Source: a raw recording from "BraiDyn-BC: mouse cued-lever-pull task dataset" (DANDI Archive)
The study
25 mice learned over 15 sessions to pull a lever with the right forelimb after a tone for water, during wide-field cortical calcium imaging. The collection was made to relate cortex-wide activity to movement and to behavioural change in learning; mice were also imaged at rest.

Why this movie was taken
It is one resting recording of many, from head-fixed, awake female VG1-GC#127 (VGluT1-Cre::Ai162, 216 days), satiated, after the day-15 task. No tones or rewards; the lever is free. GCaMP6s in excitatory neurons reports population activity through intact skull. Left panel: blue-excited fluorescence, fixed contrast. Right: blue minus violet dF/F, brighter = more active, against each pixel's 25th percentile in this clip, -7.4% (black) to +32.4% (white); some blood-flow signal remains on vessels. Olfactory bulbs top, visual cortex bottom, left hemisphere left. A 59.4 s excerpt, 199 frames, 0.3 s each (9 raw frames averaged); scale not recorded. Lever pulls: 16.7-17.1, 24.0, 28.1-28.7, 32.1, 33.3, 40.1, 46.0, 54.6, 56.2, 57.1-57.7, 58.5, 59.1 s. Licks: 3.9, 4.7-5.0, 8.3-8.5, 10.6, 16.9, 28.3, 40.0, 46.1 s. Load-sensor movement was above session average at 0-14, 16-18, 22-24, 28-30, 32-34 and 56-60 s (2 s means).

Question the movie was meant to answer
How does activity across dorsal cortex vary without cues or rewards, and does it relate to spontaneous movements, lever pulls or licks?

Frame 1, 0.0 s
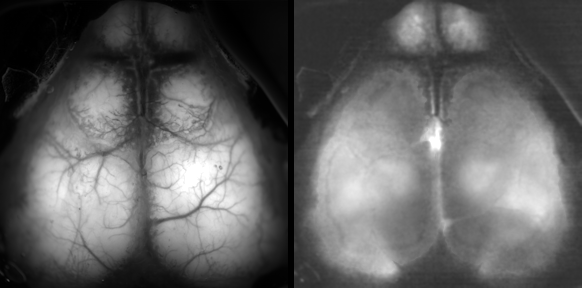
This is the dorsal cortex of an awake mouse, from the olfactory bulbs through frontal motor areas and somatosensory cortex to retrosplenial cortex along the midline and visual cortex at the back. Its excitatory neurons carry GCaMP6s, so calcium entering as they fire brightens each region; the signal pools many cell bodies and neurites and lags spiking by hundreds of milliseconds. These areas are linked by long-range, callosal and thalamic connections, so in other mice even resting activity is coordinated, often mirrored across hemispheres and strongly coupled to movement. With tones and rewards gone and thirst satisfied, the recording asks how much of that activity is spontaneous and how much accompanies self-initiated actions.

The cortex starts in a regionally active state. Both hemispheres show raised signal in a rounded medial patch, probably hindlimb and trunk somatosensory cortex, and in a lateral patch, probably barrel cortex. The olfactory bulbs and hindmost visual margin are also raised, while frontal motor, retrosplenial and medial visual cortex are lower. The load sensor reports movement, so body and whisker feedback could drive this pattern, though one frame cannot show it. The very bright midline spot follows the sinus and its tributaries, so it is probably residual blood-flow signal.

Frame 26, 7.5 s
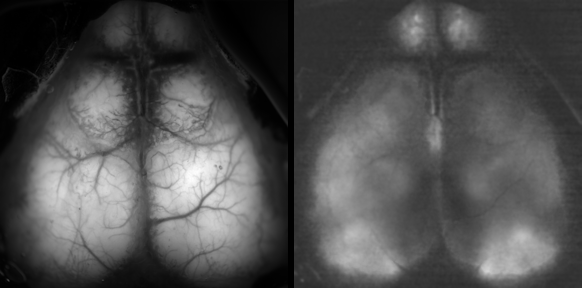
The cortex moves from a state led by somatosensory areas to one shared between visual cortex and left barrel cortex, although the load sensor stays above average throughout. The medial, probably hindlimb-trunk, patches fade within about 1 s, close to how fast GCaMP6s clears once firing drops. They partly return around 1.5-2.1 s, when barrel cortex, mainly on the left, and right posterior cortex brighten again. Right visual cortex rises during this rebound and is high by 2.1 s. Left visual cortex follows only after 3 s, and both stay high to 7.5 s, so the hemispheres join at different times before sharing a sustained state. Left barrel cortex declines slowly and at 7.5 s is still about as active as visual cortex.

Continued movement therefore does not fix one cortical pattern; perhaps the type of movement changed, weakening a simple body-feedback account. Visual drive might come from eye movements, arousal or stray light, none measured here. Frontal cortex already brightens at 1.5 s, over 2 s before the 3.9 s lick, and adds only a small step at that lick; the later licks bring none, so a lick response is unproven. Some broad dimming may be residual blood flow, since the sinus signal falls too.

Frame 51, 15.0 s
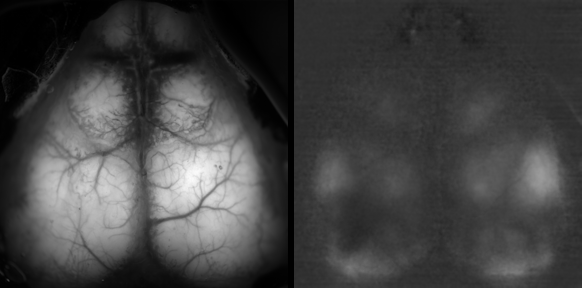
The cortex passes through two broad activations, then drops into a quiet state as body movement ends. By 8.7 s, just after licks, excitatory neurons rise along the lateral and frontal cortex, more strongly on the left, and fade by 9.9 s. At 11.4 s, after the 10.6 s lick, the right barrel region and both posterior visual areas lead instead, with medial somatosensory patches strongest at 12.0-12.3 s. Similar licks thus precede different patterns, so body movement or arousal probably shapes these states more than licking.

Most regions dim sharply by 13.8 s, near the end of above-average load-sensor movement at about 14 s; the 2 s averages cannot show which came first. The olfactory bulbs hold their signal to about 13.5 s, after frontal and lateral cortex have gone, and then fall to baseline within about 0.6 s, perhaps as sniffing or arousal subsides. Sinus signal has already gone by 11.7-12.6 s while cortex remains bright, so residual blood flow alone does not explain the activation.

From 14.4 to 15.0 s barrel cortex is focally active again, mainly on the right, perhaps from whisking, which was not measured.

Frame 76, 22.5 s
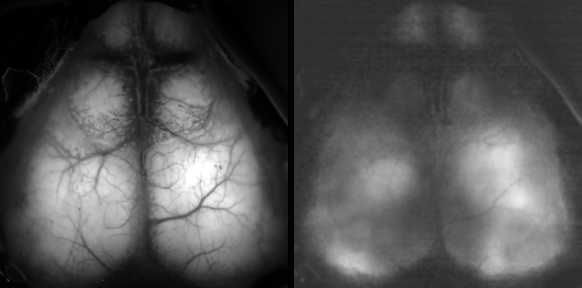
The cortex joins a brain-wide activation around the first lever pull, collapses, then builds a second one as movement resumes. Barrel cortex rises on both sides by 15.9 s, most strongly on the right, before the pull at 16.7-17.1 s. By 17.4 s medial somatosensory, frontal and posterior visual areas and the olfactory bulbs have joined. Pull, lick and body movement overlap, so their contributions cannot be separated; the right-forelimb pull does not produce a response confined to left cortex.

By 18.6 s frontal and anterior lateral cortex fall below baseline while visual cortex stays raised. The violet-excited reference implied by the two panels drops about 5-7% then over medial somatosensory and visual cortex, as a delayed blood-volume rise would do, but by under 2% over frontal cortex. The frontal undershoot therefore probably reflects reduced firing, and subtracting the reference may flatter the visual signal.

Around 19.8-20.1 s, with little body movement, both barrel regions and paired frontal patches re-emerge weakly, as at 15.0-15.9 s. This recurring pairing fits reciprocally connected whisker sensory and motor areas, though whisking was not measured. Medial and visual areas recover by 21.3 s, then strengthen at 22.5 s, especially on the right, as the bulbs brighten again, perhaps with arousal or sniffing.

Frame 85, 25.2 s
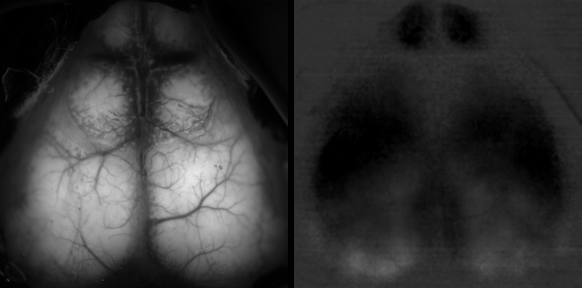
The cortex reaches the peak of its second activation and then shuts down from front to back as the movement bout ends. Excitatory activity is strongest at 22.8-23.1 s in a right focus behind medial somatosensory cortex, perhaps posterior parietal cortex, with a weaker left counterpart, while the medial somatosensory patches are similar on the two sides. The bulbs peak slightly later, at 23.4 s, but then fall with somatosensory cortex and drop below baseline while visual cortex is still raised. Their signal probably includes mitral and tufted cells, perhaps driven by sniffing.

The lever pull at 24.0 s falls during this decline, and left forelimb and motor cortex show no rise by 25.2 s. This brief pull therefore lacks the broad activation seen around the first one, suggesting that the surrounding body movement or arousal matters more.

Frontal cortex dips first, then anterior lateral cortex on both sides, while posterior visual cortex stays slightly raised. This repeats the 18.6 s undershoot more strongly and now includes the bulbs. The implied violet reference over frontal and lateral cortex is not lowered at 25.2 s, so reduced firing fits this trough better than blood-volume absorption.

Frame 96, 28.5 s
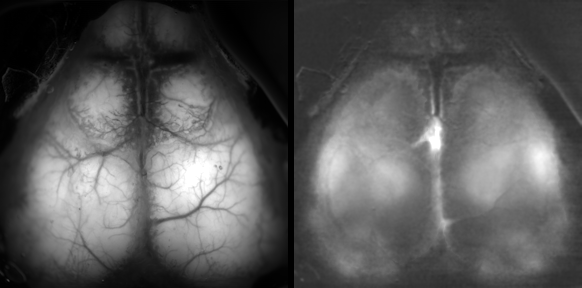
The cortex climbs out of its quiet state in steps, then joins a third broad activation as movement resumes. Paired frontal patches recover first, by 25.8 s. At 26.4 s the right barrel region is active and the left weaker; the left strengthens only by 27.9 s. This again fits linked whisker sensory and motor areas, and it starts well over a second before the pull at 28.1 s, so the pull cannot cause it. Left medial somatosensory cortex leads its right counterpart at 27.0-27.3 s, perhaps reflecting right-limb posture or preparation.

Meanwhile right visual cortex falls below baseline while a left posterior focus persists, so the hemispheres briefly decouple.

By 28.5 s, with pull, lick and movement overlapping, barrel and medial somatosensory cortex lead on both sides and frontal and visual areas rise. The bulbs barely exceed baseline, unlike in the first two activations. The sinus and tissue edges outside cortex brighten too, so blood flow or slight brain motion may inflate the widespread component.

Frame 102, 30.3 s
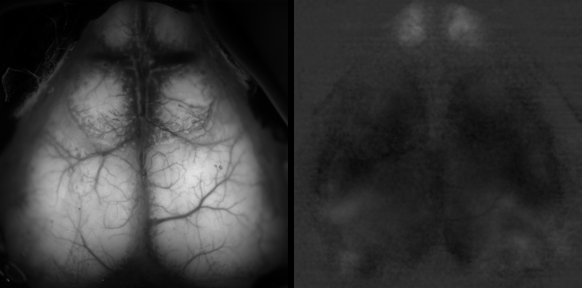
The cortex peaks at 28.8 s, just after the pull and lick, then shuts down within about 1.5 s. Excitatory activity is strongest in right barrel cortex, with medial somatosensory patches active on both sides. The sinus signal is nearly gone by 29.1 s while these areas remain bright, so blood flow or brain motion cannot explain most of the activation.

The olfactory bulbs rise only from 28.8 s, are strongest around 29.4 s and outlast the cortex. My earlier contrast with the first two activations was premature: the bulbs joined late, perhaps through sniffing.

Frontal cortex fades first, and barrel cortex persists to about 29.7 s. Lateral visual cortex dips below baseline at 30.0 s and partly recovers, while frontal and anterior lateral areas sink further by 30.3 s. A third undershoot makes this a recurring sequel to activation. The violet-excited reference falls by about 4% over somatosensory cortex at 30.0 s, so a delayed blood-volume rise does follow the activity. Because that reference is subtracted, the undershoot that remains probably reflects mainly reduced firing. Whether movement stopped first remains unresolved.

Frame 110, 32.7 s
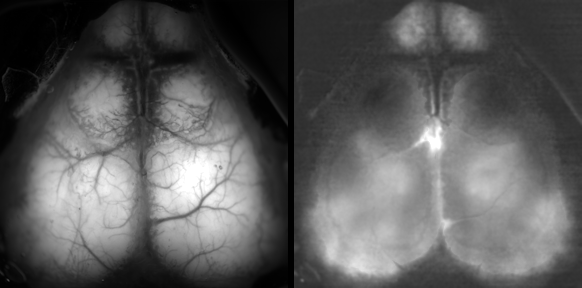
The cortex alternates among brief regional states while body movement is low, then enters a fourth broad activation around the 32.1 s pull. Lateral cortex is most depressed at 30.6 s, while paired posterior visual foci rise. By 31.2 s frontal patches and weaker barrel activity have returned, then fade. Visual cortex falls well below baseline by 31.8 s, so depression is regional and shifting, not one global shutdown.

The bulbs edge up at 31.8 s, before the pull and while cortex is still depressed, so here they do not lag; renewed sniffing or arousal might lead the bout. By 32.4 s medial somatosensory and barrel areas are active on both sides. A focus in front of the left medial patch, probably forelimb cortex, exceeds its right counterpart, as right-forelimb feedback or motor output would predict, though one pull is weak evidence.

By 32.7 s activity strengthens in posterior visual cortex while frontal areas lag. The sinus flares only then, so blood flow or brain motion probably inflates this later frame more than the onset.

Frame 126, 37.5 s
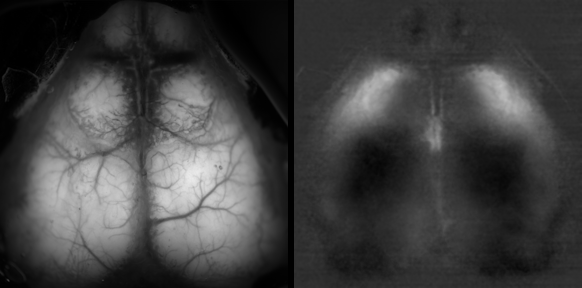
The cortex finishes its movement-linked activation, then switches abruptly between states while body movement is low. By 33.6 s, just after the second pull, medial somatosensory cortex is active on both sides. Activity extends forward toward probable forelimb cortex on both sides too, which weakens the left-sided pull response I suggested. Left visual cortex is strongest and outlasts the fall, while barrel cortex dips by 34.2 s.

At 36.0 s excitatory neurons activate across nearly the whole cortex within one 0.3 s step, frontal areas rising from about 2 to 19%, without a pull, a lick or above-average movement. This collapses by 36.6 s. At 36.9 s a second step lights frontal and lateral cortex on both sides to about 20-25%, while medial somatosensory cortex stays near baseline. Broad activation therefore does not require a large movement bout, though a twitch, facial movement or arousal shift could be missed.

By 37.5 s the lateral part has gone and symmetric frontal bands, probably anterolateral motor cortex, remain strongly active while somatosensory cortex is deeply depressed and the bulbs are near baseline. Callosal coupling or shared thalamic input could synchronise the bands. This area controls the tongue and jaw in other mice, but the next lick is 2.5 s away, so unmeasured orofacial movement or internally generated activity remains possible.

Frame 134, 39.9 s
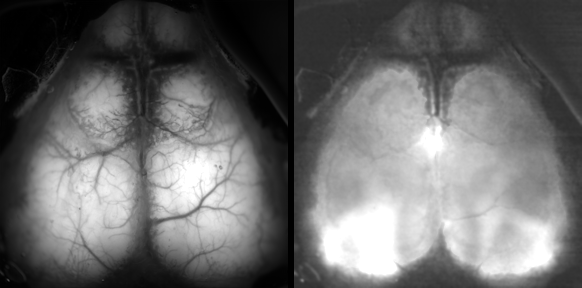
The cortex hands activity from front to back in brief steps, then enters a very strong activation dominated by visual cortex. The paired frontal bands fade by 37.8 s, over 2 s before the lick, so they are unlikely to be its immediate motor command. At 38.4 s excitatory neurons surge again through frontal and lateral cortex, from near baseline to over 20% in one step, while medial somatosensory cortex rises less. This is a third abrupt frontal-lateral surge without a recorded action. As it fades, retrosplenial cortex and a right visual focus stand out at 38.7-39.0 s, and retrosplenial cortex stays raised at 39.3 s as lateral cortex sinks.

Left visual cortex rises weakly by 39.6 s, before the 40.0 s lick and 40.1 s pull, so neither can start this shift. At 39.9 s both visual areas surge, the left over a larger area, and the rest of the cortex joins; this averaged frame may overlap both actions. Eye movement, arousal or stray light could drive vision, without above-average body movement. The sinus and outer tissue brighten too, but the violet-excited reference changes by only a few per cent over cortex, so most of the visual peak is probably calcium.

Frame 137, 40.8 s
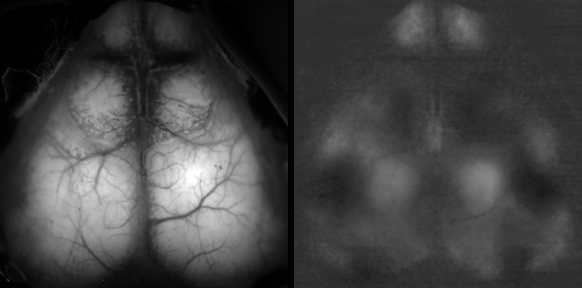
The cortex drops out of the visual activation and shifts to a body-and-face somatosensory pattern just after the lick and pull. Medial somatosensory patches, strongest on the right, and paired foci in anterior lateral cortex stand out by 40.5 s and persist at 40.8 s, while barrel cortex sinks below baseline. The lateral foci probably lie in mouth or face cortex, so lick feedback is plausible. A left focus in probable forelimb cortex, with no equally clear right partner, appears after the pull and fades by 40.8 s. This cautiously revives the right-forelimb response I had weakened.

Visual cortex loses about half of its signal by 40.2 s and most of it by 40.5 s. That is fast for GCaMP6s, but neither the violet-excited reference nor light outside the tissue follows it, and brain shift is too small to matter. The visual neurons therefore probably fired in a brief volley rather than entering a sustained state. The sinus stays bright at 40.2 s, but fades by 40.5 s.

The bulbs strengthen as frontal cortex dims, repeating their late persistence, perhaps through sniffing.

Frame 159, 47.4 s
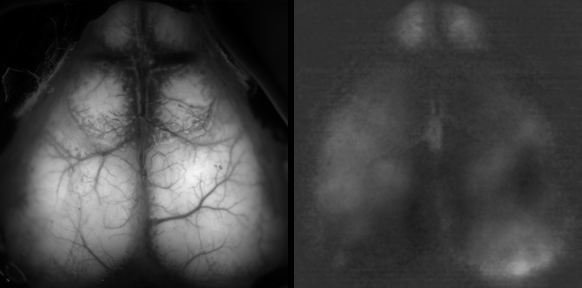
The cortex falls into deep depression twice, then recovers in stages before another pull and lick. At 41.4 s frontal, barrel and visual areas are low together. After a slight recovery at 42.0-42.3 s, somatosensory cortex is lowest at 42.9 s, especially on the right, with right posterior visual cortex partly spared. The olfactory bulbs remain bright, so this is not a brain-wide loss of signal. The violet-excited reference is not lowered at 42.9 s, so reduced firing fits the second trough better than blood-volume absorption.

Anterolateral frontal bands return first, by 44.1 s, while medial somatosensory cortex stays low. The bulbs sink below baseline from 44.4 s, before paired retrosplenial areas rise at 45.0 s. Retrosplenial activity also preceded the 40 s actions, perhaps through internal or arousal-related drive, but two cases cannot establish a link.

At 45.9 s, in the step that spans the 46.0 s pull, both barrel regions brighten sharply, the right most, with paired frontal patches. The sinus and tissue edges flare most at 46.2 s, so blood flow cannot explain the first response. A left-weighted focus in probable forelimb cortex follows at 46.2-46.5 s, as after the 40.1 s pull. By 46.8-47.4 s the bulbs have recovered and right visual cortex dominates without a left partner, so the shared visual state of 39.9 s is not obligatory.

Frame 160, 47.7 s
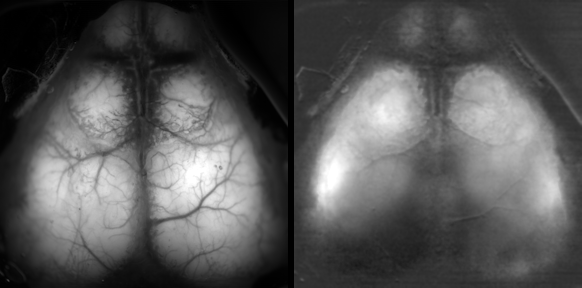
Excitatory neurons across frontal and lateral cortex activate together within one 0.3 s step, left frontal cortex rising from about 3 to 24%, with no recorded pull or lick and no above-average body movement. Both hemispheres join, but left frontal cortex and a far-lateral focus, perhaps face or secondary somatosensory cortex, are strongest. The right lateral focus is a weaker partner, while medial somatosensory cortex rises modestly and retrosplenial and left visual cortex stay low. This repeats the abrupt surges at 36.0, 36.9 and 38.4 s.

A whisker or facial twitch, or internally generated activity shared through callosal and thalamic links, could produce this pattern. Abnormal synchrony is another possibility: some other GCaMP6 lines show brief, symmetric anterolateral events that resemble interictal spikes (PMC5604087), and 0.3 s averaging cannot exclude them here.

The sinus brightens less than the cortex around it and the violet-excited reference hardly changes, which argues against a blood-flow surge. Vessel borders sharpen because the brain shifts slightly, as a twitch might cause, but the shift is too small to add more than about 1% to the signal.

Right visual cortex shrinks to a faint focus, continuing a decline that began after 46.8 s, and the bulbs keep their weak signal.

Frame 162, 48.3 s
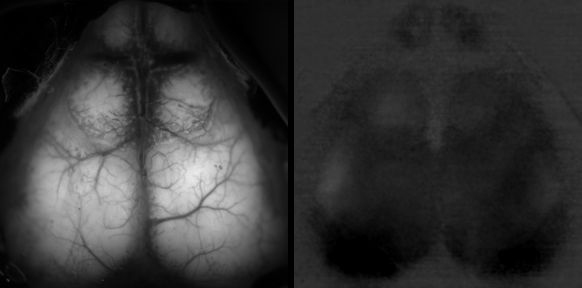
The cortex shuts down within 0.6 s, leaving traces of the frontal-lateral pattern and a deep trough in visual cortex. By 48.0 s the excitatory signal has fallen by more than half in frontal and far-lateral areas on both sides. By 48.3 s only weak left frontal and left lateral foci remain, with at most a trace on the right. The drop is fast for GCaMP6s, but the violet-excited reference does not follow it and brain shift is too small to explain it. It therefore probably marks the abrupt end of synchronous firing. The surviving foci lie where activity was strongest, supporting a left-weighted response.

Visual cortex falls far below baseline on both sides, including the right area that dominated at 47.4 s. The violet-excited reference is not clearly lowered there, so reduced firing is more likely than delayed blood-volume absorption; baseline is relative to this clip, so this does not mean silence. The bulbs also drop below baseline by 48.3 s, so their late persistence after cortical activation is not a fixed rule.

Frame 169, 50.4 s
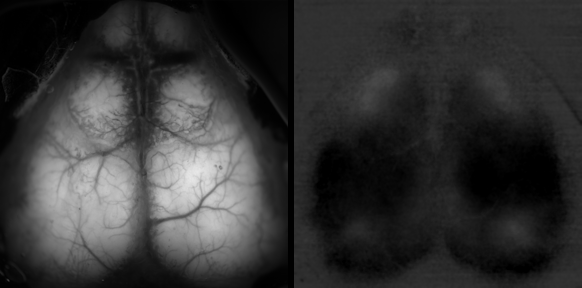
The cortex reaches a near-global trough, then recovers into a pattern seen twice before: active frontal bands with depressed somatosensory cortex. At 48.6 s almost all of both hemispheres is far below baseline. The violet-excited reference is not lowered, so blood-volume absorption explains little and excitatory neurons have probably reduced firing together. In quiet wakefulness or non-REM sleep, cortex can alternate between large-scale active and silent states (PMC5444901), but no measure of arousal was made here. Frontal and visual areas recover first, while lateral somatosensory cortex stays lowest at 48.9 s.

By 49.2 s medial frontal and retrosplenial strips and left posterior cortex rise beside a darkened sinus. Lateral frontal cortex follows by 49.8 s, more on the left, and by 50.4 s paired anterolateral bands, weak and mainly left, and posterior visual foci, stronger on the right, flank deeply depressed barrel cortex. Without a pull, lick or above-average movement, this resembles 37.5 and 44.1 s, favouring a recurring internal state, although facial movement remains possible.

The olfactory bulbs brighten from 49.2 to 50.1 s while much of the cortex is low, perhaps with sniffing, and return to near baseline by 50.4 s with no brain shift that could explain the loss.

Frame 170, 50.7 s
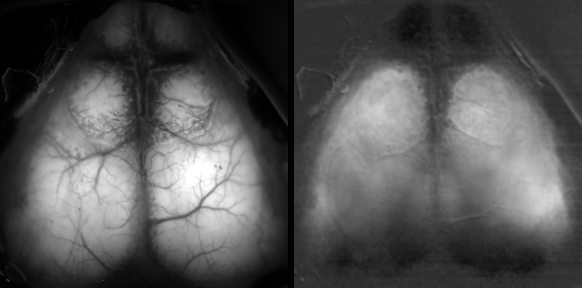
Excitatory neurons across frontal, somatosensory and lateral cortex activate together within one 0.3 s step, reversing the deep barrel-region depression, with no recorded pull or lick and no above-average body movement. Both frontal areas are strongly active, but a right posterolateral focus, probably caudal barrel or neighbouring auditory cortex, is strongest, with a weaker left partner. The frontal-lateral pattern repeats 47.7 s, but its lateral peak has switched hemispheres, so the left weighting there is not a fixed trait. A whisker twitch or unmeasured sound could drive it, as could internally generated activity spreading from the frontal bands, or abnormal synchrony.

Raw fluorescence rises by about as much as the corrected signal, while the violet-excited reference hardly changes, so this is calcium rather than blood flow. Vessel borders and outer tissue edges sharpen as at 47.7 s, and the brain shifts slightly, which suggests a small unrecorded movement but adds only about 1% to the signal even at the right lateral edge. Hindmost visual cortex stays below baseline, and the bulbs dip slightly as the rest of the cortex surges, so the activation is regional.

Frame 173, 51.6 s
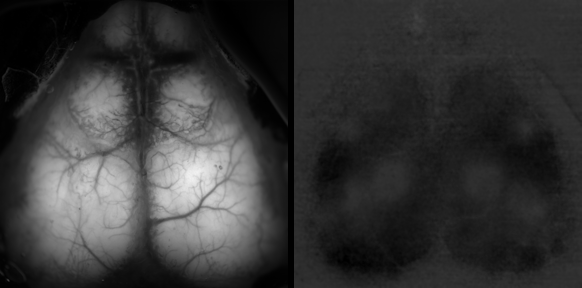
The cortex collapses from its frontal-lateral activation into another undershoot within 0.9 s, with no recorded pull or lick and low body movement. Frontal signal roughly halves by 51.0 s, while the right posterolateral focus remains strongest and leaves a trace at 51.3 s. Because that focus also outlasts the sharp vessel outlines, its excitatory activity is probably real and slightly longer than that of frontal cortex. The speed of the fall again suggests that many neurons stopped firing together.

By 51.6 s anterior lateral cortex, probably including face and anterior barrel areas, and posterior visual cortex are lowest. Paired medial somatosensory patches stay near baseline, the left distinct by 51.3 s and the right only by 51.6 s. They are probably spared rather than newly activated. The violet-excited reference is not lowered over lateral or visual cortex, so reduced firing fits this undershoot better than blood-volume absorption.

The bulbs return to near baseline by 51.0 s, while visual cortex stays low, so the two do not share one control.

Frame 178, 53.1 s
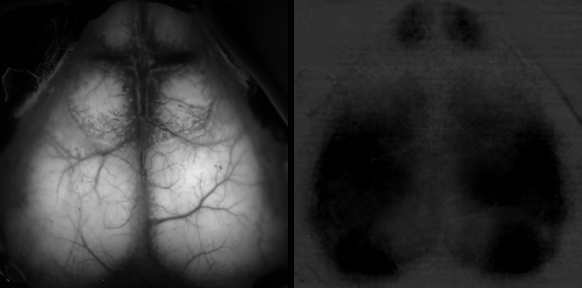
Left visual cortex activates almost alone, then much of the cortex falls into another trough, with no recorded pull or lick and low body movement. Its excitatory neurons climb from below baseline at 51.6 s to a peak of about 24% at 52.2 s, while most of right visual cortex sinks. Mouse visual cortex is driven mainly by the opposite eye, so right-eye input is possible, as is internally generated activity. A narrow right lateral visual strip rises too, perhaps through callosal axons, which concentrate near the V1 border in rodents.

No strong vessel or tissue outlines accompany the peak, so one-sided visual states are credible. The peak falls to 7% in one 0.3 s step without any brain shift, so falls this fast are not a sign of motion here.

Paired frontal bands join at 52.2 s and linger at 52.5 s as left visual signal fades. Somatosensory cortex then darkens, followed by left visual cortex by 53.1 s, while retrosplenial cortex is relatively spared. The violet-excited reference drops about 6% in left visual cortex after its activation, as a local blood-volume rise would do, but not in somatosensory cortex, where reduced firing is the better explanation. The bulbs dip from 52.2 s, before the deepest cortical trough, and stay low.

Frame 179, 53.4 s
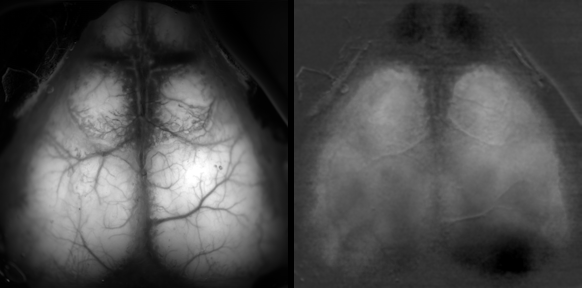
Excitatory neurons in frontal and lateral cortex activate together within one 0.3 s step, lifting most of the cortex out of its trough. No pull or lick is recorded, body movement is low, and the next pull is 1.2 s away. Both frontal areas are strongest, with anterior lateral cortex joining about equally on the two sides and medial somatosensory patches rising less. This is the sixth such surge, after 36.0, 36.9, 38.4, 47.7 and 50.7 s. Their spacing ranges from about 1 to 9 s, so they recur without a fixed rhythm.

Vessel borders and tissue edges sharpen again, with a slight brain shift. A brief twitch, hidden by the 2 s load-sensor averages, could both shift the brain and activate cortex, though internally generated activity or abnormal synchrony remains possible. The shift is far too small to produce the surge itself.

Right visual cortex stays deeply depressed while the left recovers, and the bulbs remain low. The surge is therefore not a uniform optical change, and the hemispheres' visual areas are again decoupled while their frontal areas act together.

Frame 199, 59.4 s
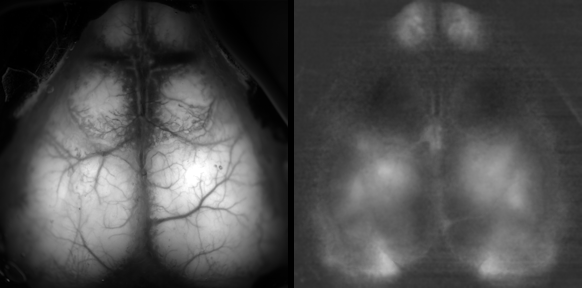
The cortex swaps its frontal-lateral state for a sustained somatosensory-visual one as movement resumes. At 53.7 s left visual cortex flashes to about 23% for a single 0.3 s step, with a narrow right lateral strip, repeating the one-sided event of 52.2 s. Anterolateral frontal cortex then strengthens from 54.0 s, before the 54.6 s pull, while the bulbs and visual areas are low. Around that pull the frontal-lateral signal peaks near 20%, medial somatosensory cortex joins and the sinus flares at 54.6-54.9 s. Probable forelimb cortex is then briefly stronger on the left, as after the 40.1 and 46.0 s pulls.

By 55.5 s frontal activity has gone, and medial somatosensory patches, right visual cortex and the bulbs stand out before the 56.2 s pull and the above-average movement from 56 s. Arousal or early posture changes could lead the bout. Medial somatosensory cortex then stays active on both sides through repeated pulls, probably driven by body feedback. Left visual cortex joins by 58.5 s, with right posterior parietal activity. Frontal cortex stays depressed for about 3 s, so this low is not merely a brief post-activation undershoot.

This ending resembles the moving state at 0 s. Here cortical pattern follows sustained movement better than individual pulls, while frontal-lateral surges arise without recorded actions.

